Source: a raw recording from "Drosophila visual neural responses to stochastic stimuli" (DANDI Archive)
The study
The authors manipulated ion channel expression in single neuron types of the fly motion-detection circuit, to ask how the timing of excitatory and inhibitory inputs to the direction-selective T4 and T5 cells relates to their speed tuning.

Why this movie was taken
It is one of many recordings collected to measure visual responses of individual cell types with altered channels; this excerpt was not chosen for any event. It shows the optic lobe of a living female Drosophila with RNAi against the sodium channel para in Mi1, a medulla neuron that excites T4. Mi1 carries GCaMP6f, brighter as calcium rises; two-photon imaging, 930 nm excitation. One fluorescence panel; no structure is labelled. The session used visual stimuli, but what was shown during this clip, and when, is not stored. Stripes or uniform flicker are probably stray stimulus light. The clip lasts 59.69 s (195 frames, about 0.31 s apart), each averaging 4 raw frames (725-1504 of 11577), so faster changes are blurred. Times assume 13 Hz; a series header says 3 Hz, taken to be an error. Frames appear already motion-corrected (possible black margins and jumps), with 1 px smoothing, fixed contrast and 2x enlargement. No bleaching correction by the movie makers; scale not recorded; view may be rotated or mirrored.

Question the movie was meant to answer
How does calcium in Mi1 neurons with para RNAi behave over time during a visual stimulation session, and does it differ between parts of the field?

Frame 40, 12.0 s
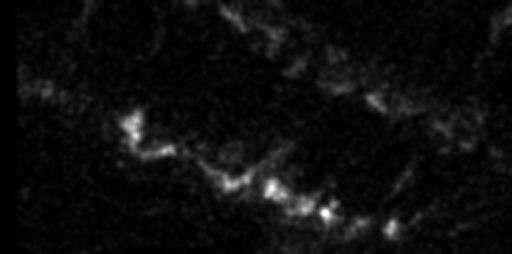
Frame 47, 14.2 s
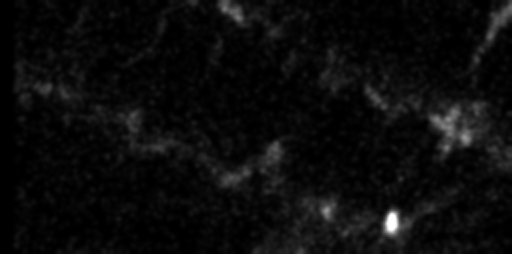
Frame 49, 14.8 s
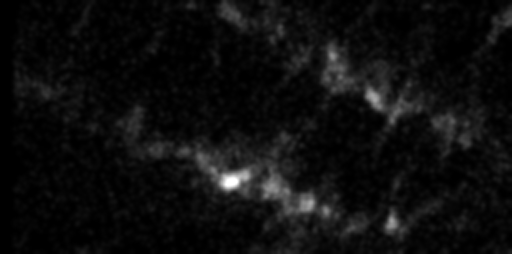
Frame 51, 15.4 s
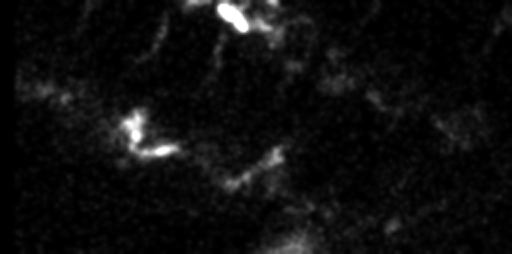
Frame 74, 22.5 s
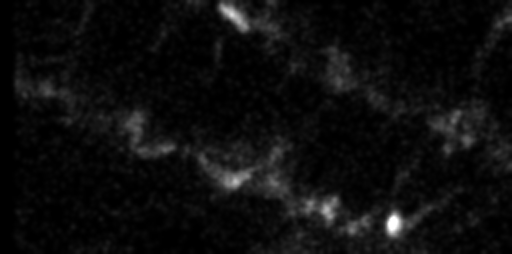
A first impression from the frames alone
The opposite row joins the sweeps but barely joins slower responses of the lower row. Both rows flare in step during sweeps, so the opposite row has usable indicator. Yet near 11-12 s, 29-36 s and 51 s the lower row is strong and the opposite row gains little. If these are layers of the same Mi1 cells, calcium differs by compartment: one layer would pass fast transients and the other would also show slow or local drive. That matters here because T4 is driven only from the output layer, and losing para could weaken spread between layers. Different cells, or unequal saturation and gain, remain possible.

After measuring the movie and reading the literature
Two Mi1 bands share sweeps, not all responses
In one fly, two bands of Mi1 nerve-cell branches brighten about equally in some waves of activity, but in 4 of 10 episodes one band brightens with much less in the other; whether the bands belong to the same cells is unresolved, how long an episode lasts does not explain it, and two flies of the same genotype did not show it.

Mi1 neurons carry light-increment signals through the medulla and arborise in several layers. In this clip two bands of Mi1 arbors cross the field. The first reader saw both flare in fast sweeps while the upper one barely joined slower responses.

The fast/slow rule did not survive. With events found from the lower band alone, the upper/lower ratio was low (0.24-0.54) in 4 of 10 events and 0.79-1.23 in 6 of 10, but unrelated to event duration (rho 0.16, p=0.67). Two of the low events are brief and confined to one lower spot, leaving two widespread ones, at 11 and 51 s. The upper band never fires without the lower (0 of 8).

What remains is real in the pixels. With epochs set by hand the two classes do not overlap (0.25-0.43 against 0.69-1.43), though that choice was circular and clipped the edges of two events. In 7 of 9 spot pairs, which share spots, all slow ratios lie below all sweep ratios. Clipping and gamma do not create it, nor do motion or fading. Averaging four raw frames is the same for both bands, so it cannot make the split, but it hides fast differences. The excerpt is 60 s of a session about fifteen times longer. A single optical section could produce it, by showing different cells in the two bands.

That last possibility stays open. Two of nine pairs do not separate, and one of them, at the far right, is the best linked: both ends rise together at 22 s (r=0.93). Some processes leave the plane. The best upper match to the left lower spot is weak at 12 and 32 s but not at 22 or 51 s. On the other side, most upper spots cannot be rebuilt from any mixture of lower spots. I put same-cell compartments and different cells at about 40% each.

The T4 argument is weak: the bands are more likely M1 and M5, with the T4 output layer out of frame (inference). A para role is untested: no unmanipulated control exists, and 0 of 2 other para-RNAi flies repeat the split (r=0.98 and 0.88), though stimulus and layers may differ.

The record mentions no layer comparison; the paper could not be opened. The nearest paper opened, PMC13211874, reports layer-dependent amplitude in C2/C3 and Mi1 terminals only. What is left as new is one fly's event-dependent ratio between two Mi1 bands, of modest interest.

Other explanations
A. Different cells in the optical section (about 40%, equal to the leading reading): lower arbors whose upper arbors are out of plane, and the reverse. For: processes leave the plane; the one well-linked pair barely splits; 33-35 s is one lower spot. Against: at 11 and 51 s nearly every lower spot is strong and most in-frame upper spots are weak, which needs a tilt and a spatially restricted stimulus.

B. One fixed nonlinearity, indicator saturation or clipping (about 8%): against, differences at matched moderate levels without clipped pixels, and the 43 s sweep gives U1b/L1 0.84 at a lower peak of 3.8; but many matched bins were not significant.

C. Linear temporal filtering, upper row more transient (about 8%): against, held-out filter models gave at most a 0.02 gain in R2 over a scale factor, and ratio does not depend on duration. Averaging to 0.3 s and few events limit this.

D. Motion, focus, bleaching or stray light (about 4%): against, small shifts, a split between rows in the same frames that reverses at the next sweep; background rises only after about 54.5 s.

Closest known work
Nearest opened: PMC13211874 (passages). Same: layer-by-layer GCaMP imaging in the medulla, larger C2/C3 amplitude in M1; Mi1 ON response transient then plateau, shaped by C2. Differs: C2/C3 kinetics similar between layers; Mi1 shown for axon terminals only. Left as new: an event-dependent ratio between two Mi1 bands in one fly, if they are the same cells.

PMC6079023 (opened, passages): Mi1 calcium in layers 8-10 with optogenetic L1 drive, ex vivo; one region, no layer comparison.

PMC5435463 (opened, passages): connectome, Mi1 as main T4 input with unicolumnar M10 arbor; no physiology of layers.

PMC7485980 (opened, passages): serotonin receptors, Mi1-like cells; no Mi1 layer physiology in the passages read.

From memory, not opened: Yang et al. 2016 (Cell), subcellular voltage and calcium imaging of fly visual interneurons. A lead only; the id tried was unavailable and a title search missed it. It could already contain this.

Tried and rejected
Fast versus slow: failed blind (rho 0.16, p=0.67, n=10). Pairing U5 with L5 by appearance: rejected, Ur follows L5 at r=0.93 against 0.77 or less, and the L5 split mostly vanished. Fixed monotonic map, linear filter and both combined: none clearly beat a scale factor on held-out blocks. Neurite profiles as proof of a within-cell gradient: not accepted, mid-way signals are near noise or leave the plane. Soma identity of the blob at the bottom edge: only suggestive. Lower arm L2b, which peaks about 1 s after several sweeps, was left out of row totals.

